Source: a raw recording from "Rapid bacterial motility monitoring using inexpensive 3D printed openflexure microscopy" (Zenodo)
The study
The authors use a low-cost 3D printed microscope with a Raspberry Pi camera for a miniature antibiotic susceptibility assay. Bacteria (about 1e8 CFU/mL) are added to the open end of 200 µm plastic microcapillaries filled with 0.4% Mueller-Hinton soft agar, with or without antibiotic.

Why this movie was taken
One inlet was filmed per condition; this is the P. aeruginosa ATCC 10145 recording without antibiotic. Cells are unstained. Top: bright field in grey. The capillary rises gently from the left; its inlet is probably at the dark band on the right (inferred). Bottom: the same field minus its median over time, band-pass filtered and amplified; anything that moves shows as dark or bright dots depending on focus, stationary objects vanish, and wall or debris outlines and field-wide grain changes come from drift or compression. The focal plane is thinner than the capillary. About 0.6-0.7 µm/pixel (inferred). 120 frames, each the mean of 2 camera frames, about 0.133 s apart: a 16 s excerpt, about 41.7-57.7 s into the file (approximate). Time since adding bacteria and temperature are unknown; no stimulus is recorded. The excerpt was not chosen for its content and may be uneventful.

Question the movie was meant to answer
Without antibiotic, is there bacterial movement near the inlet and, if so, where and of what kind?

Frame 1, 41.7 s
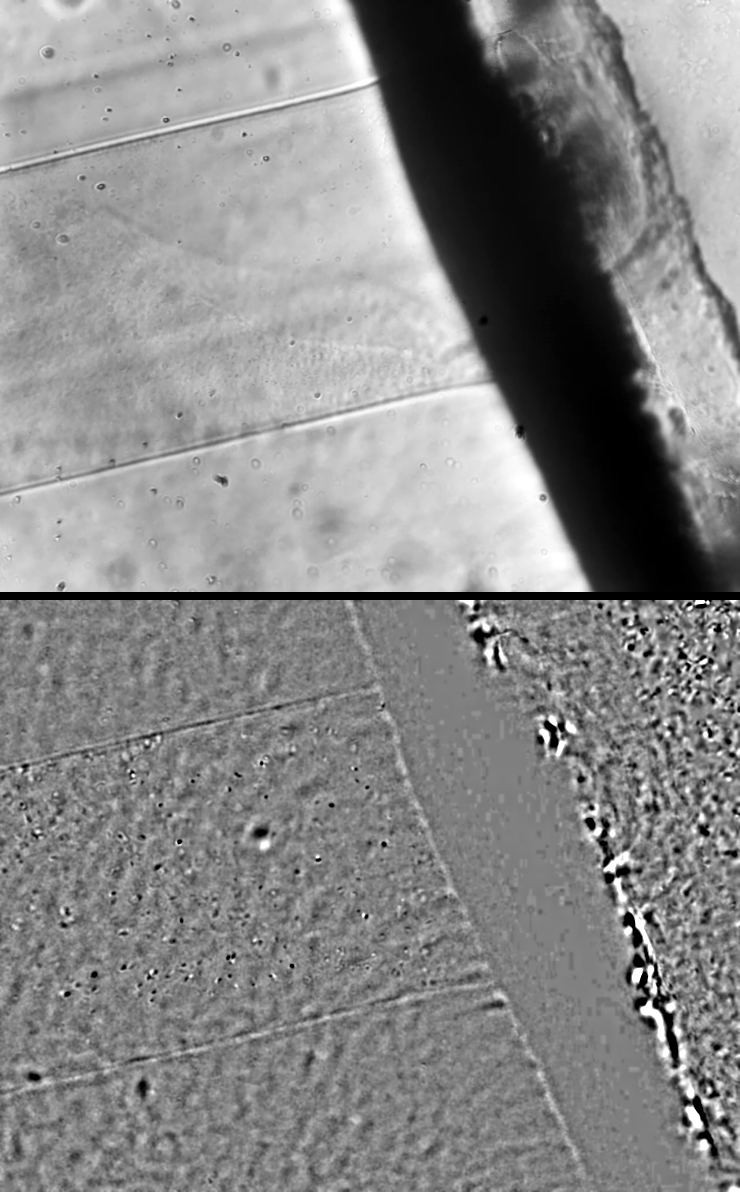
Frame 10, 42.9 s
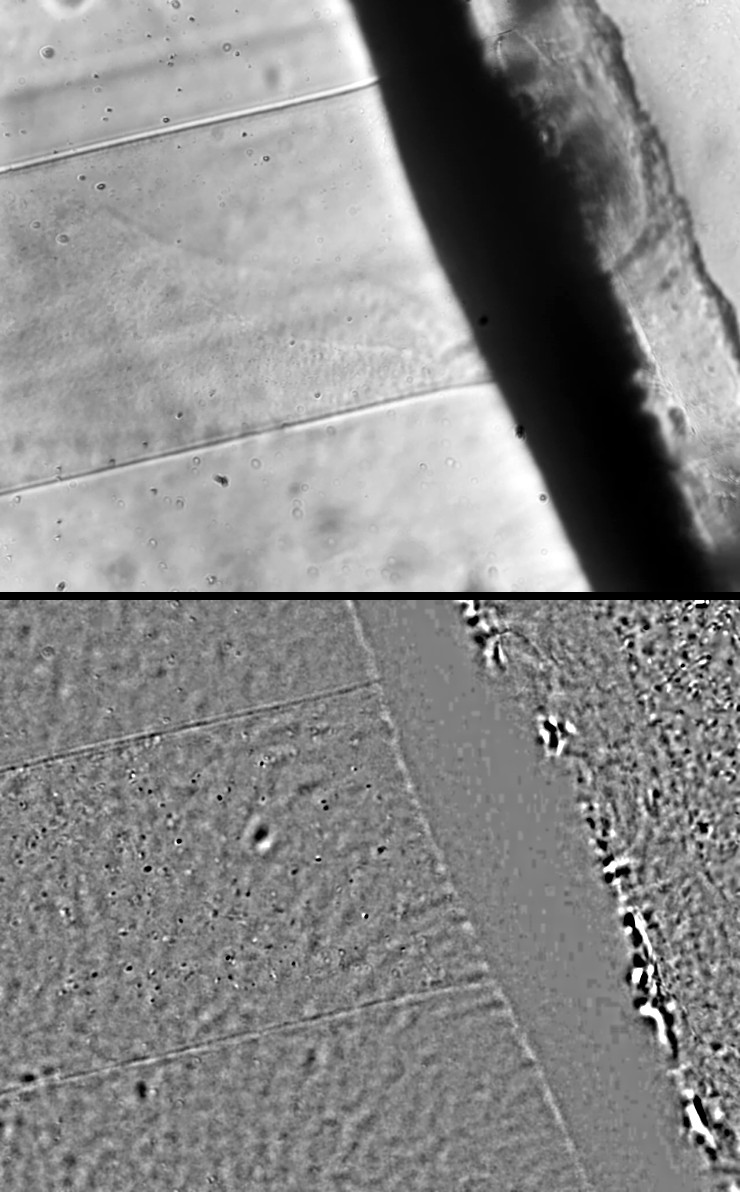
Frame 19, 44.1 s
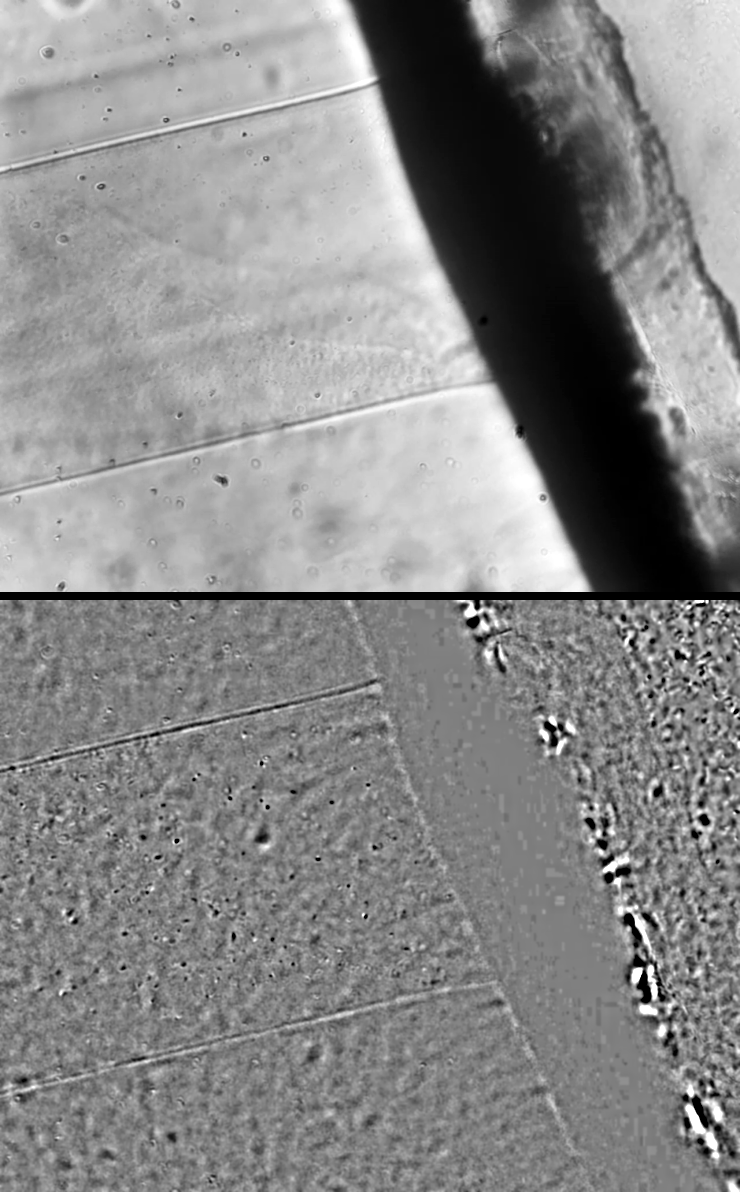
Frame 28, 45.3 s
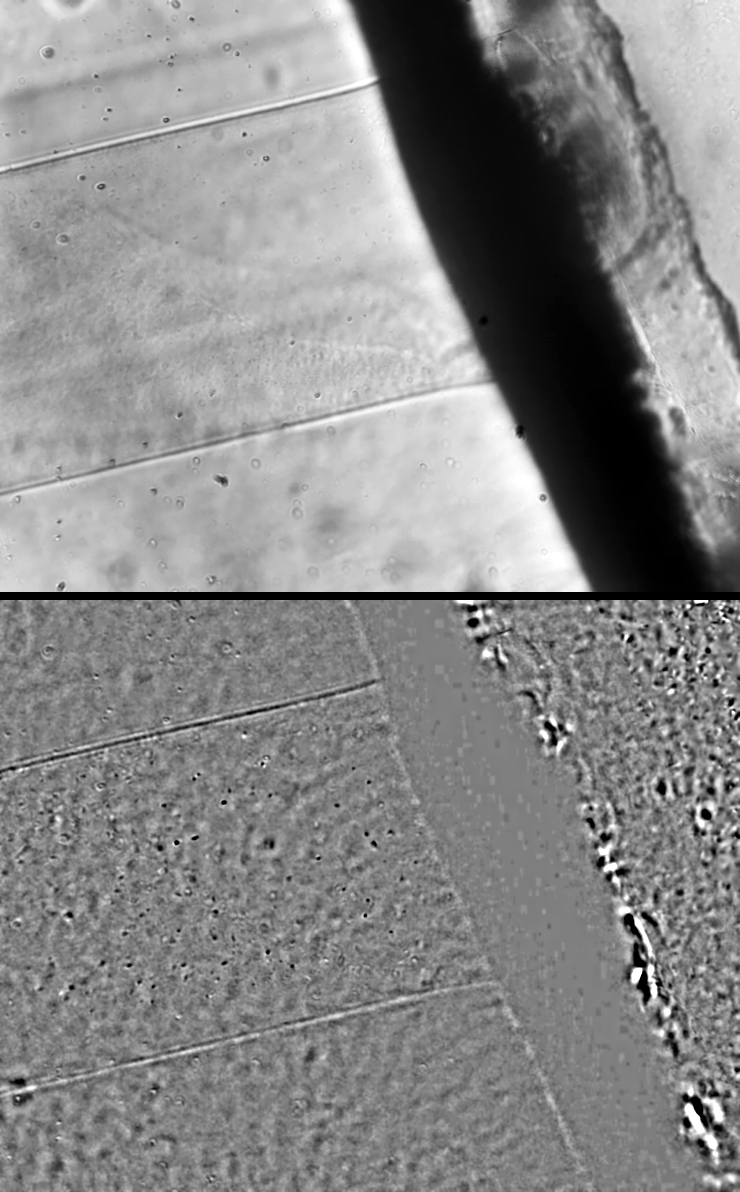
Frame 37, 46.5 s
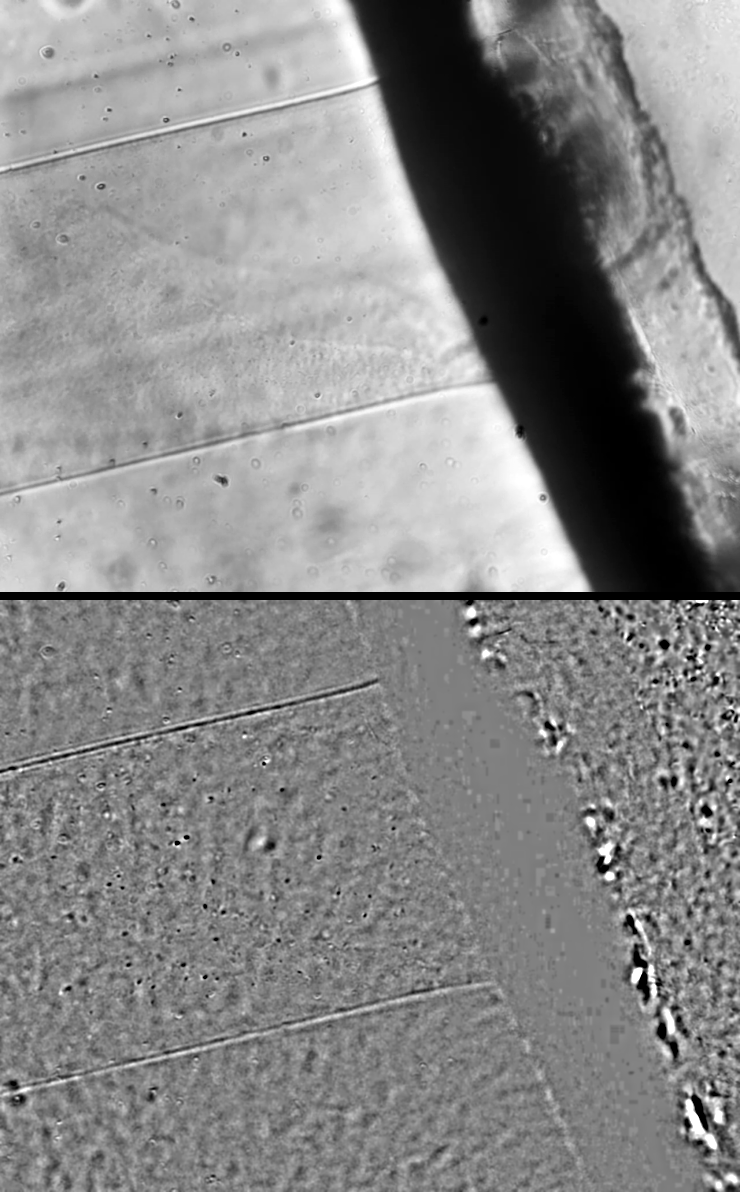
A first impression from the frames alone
Runs of 40-65 µm at nearly liquid speed in a nominal 0.4% agar. Seen in frames: individual cells hold nearly straight courses for tens of µm at about 20-30 µm/s, for example mid-lumen toward the lower wall at 41.7-44.1 s, about 60 µm in three seconds around 50-52 s, and about 42 µm at 56-57.7 s. Established knowledge: the mesh of soft agar normally breaks swimming into hops of a few µm. Inference: the runners are in open liquid, such as channels, a diluted inlet plug, a syneresis layer or a gap where the gel has parted from the wall. If so, the assay at this inlet reads swimming in liquid rather than migration through gel, which affects how motility loss under drug should be interpreted.

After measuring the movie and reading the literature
Long straight swims in supposedly gel-filled tube
In one untreated recording, a minority of Pseudomonas cells swim tens of µm almost straight at about 20-30 µm per second inside a tube said to hold 0.4% soft agar, farther than published runs in gel would suggest, but the movie cannot show whether they are in liquid or in loose gel.

What cannot be settled comes first. Beads, a z-stack and a plain-broth control would decide between gel and liquid; none exists here. There is one untreated movie, so repetition is untestable.

What is seen is solid. In this 16 s excerpt, 30 of 616 tracks are straight runs above 20 µm and 7 exceed 40 µm. Shuffled frames give none above 10 µm, and the paths are visible in projections. The clearest five cover 41-66 µm at 22-31 µm/s without a resolved pause. The count above 20 µm is stable across settings (21-35), but the count above 40 µm is not (1-7). One quoted example tracks to 32 µm rather than 42. Running is a minority behaviour: 60% of tracks have a net displacement below 2 µm.

Are these runs longer than gel should allow? Probably. P. putida averages 8 µm per run in 0.25% agar and 5 µm in 0.3%. Simulated cells with those run lengths, injected into this movie at about the stated density, gave 6 and 0 tracked runs above 20 µm and none above 40; mean runs of 15 µm gave 15 and 0, and near-liquid cells 48 and 18. The movie's 30 and 7 fall between the last two. This is inference across species and agar batches. The true density is unknown, and strict tracking leaves only 1 of 27 runs above 40 µm, so ordinary gel is unlikely, not excluded.

The first reader inferred open liquid. Slow cells are internal tracers and give a mixed answer. Of 144 long slow tracks, 48 are far more confined than injected free cells, while about a quarter move as freely as those. Distances from runs do not separate caged cells from others (p=0.52), yet the caged share is lower near runs (25% against 41%). Loose, uneven gel fits best, at about even odds; a liquid layer stacked over gel remains open.

Flow is not the cause, since slow dots drift only 0.09 µm/s, although runs lean inward, 35 of 47. Projection and the thin focus shorten runs; false joins could lengthen a few.

The drug movies show almost no runs (0 of 2108, 0 of 1481, 5 of 751 above 10 µm), but crowding weakens the two zeros.

The source paper reports free swimming and migration over 300 µm, but no run lengths or gel check. The nearest study, PMC13188907, tracks P. aeruginosa in 0.05-0.2% agar. What remains new is a modest caution about one capillary: its filling may not behave as a uniform 0.4% gel.

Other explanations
A. Open liquid: diluted inlet plug, syneresis layer or gap (about 32%). FOR: speeds near the ~30 µm/s liquid peak of this species; no resolved pause in the fastest runs; 23-28% of slow tracks have MSD(2 s) >3 µm², as for free diffusion; caged cells are fewer near runs. AGAINST: 25% of the 69 slow tracks within 10 µm of a run are caged; runs are not confined to the wall. A liquid layer above or below gel would project like this and is not excluded.
B. Ordinary gel with rare long runs (about 15%). FOR: pores quoted for 0.25% agar span 0.74-4.8 µm; strict tracking leaves as few as 1 run >40 µm. AGAINST: 21-35 runs >20 µm against 0-6 in simulated gel at about the stated density; mean pore 0.72 µm already at 0.2% agar.
C. Flow (<3%). Slow dots drift 0.09 µm/s, stage drift <0.4 px, runs go many ways. AGAINST my dismissal: runs >15 µm are biased inward, 35 of 47, p=0.001. It was 4 of 5 in bright-focus runs, p=0.38, and tracks from one cell are not independent. Net inward swimming is possible and untested.
D. Artefact (<1% for the existence of runs >20 µm). Median subtraction, band-pass and compression do not create runs in the plastic outside (0) or in shuffled frames (0). Projection into 2D and the thin focus shorten runs. Two-frame averaging slightly blurs them. False joins could lengthen the >40 µm class.

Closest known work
Nearest: PMC13188907 (opened, passages), P. aeruginosa in 0.05-0.2% agar, 3D tracking. Same: runs interrupted by confinement, liquid speed peak about 30 µm/s. Differs: nominal 0.4% agar here, with runs of tens of µm. Left as new: only that this assay's filling at one inlet allows such runs. No mean run length was found in the passages I read.
PMC12205082 (opened, passages): P. putida in 0.25% and 0.3% agar, mean runs 8 and 5 µm with long dwells. Same: running and immobile phases. Differs: species, and longer runs here.
PMC6502825 (opened, passages): E. coli in packed hydrogel, mean hops 2.1-3.2 µm and trapping in about 1 µm regions. Same: hop/trap picture. Differs: species and medium.
PMC3909247 (opened, one passage): P. aeruginosa free-swimming patterns; no usable speed found.
PMC9699482 (opened, source).
PMC9765564 (not opened, a check listing): P. putida stators in liquid and semisolid agar.

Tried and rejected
Loose linker: as many long tracks in shuffled as in real frames. First tracking script gave no output. First injection too faint to be used; repeated brighter. Raw top-panel MSD: dominated by fixed texture and debris; outside baselines in the drug movies moved more than lumen dots, so not used. An arithmetic prediction of 2.5 and 0.5 of 30 runs >40 µm from one tracker setting was dropped as main evidence after a check showed the >40 µm count varies from 1 to 7; simulated cells replace it. Separation of caged from running cells: distance test null, near/far fractions lean to separation. Inward bias: not made a finding. Searches on gel gaps, heterogeneity and syneresis found no paper on this assay fault.

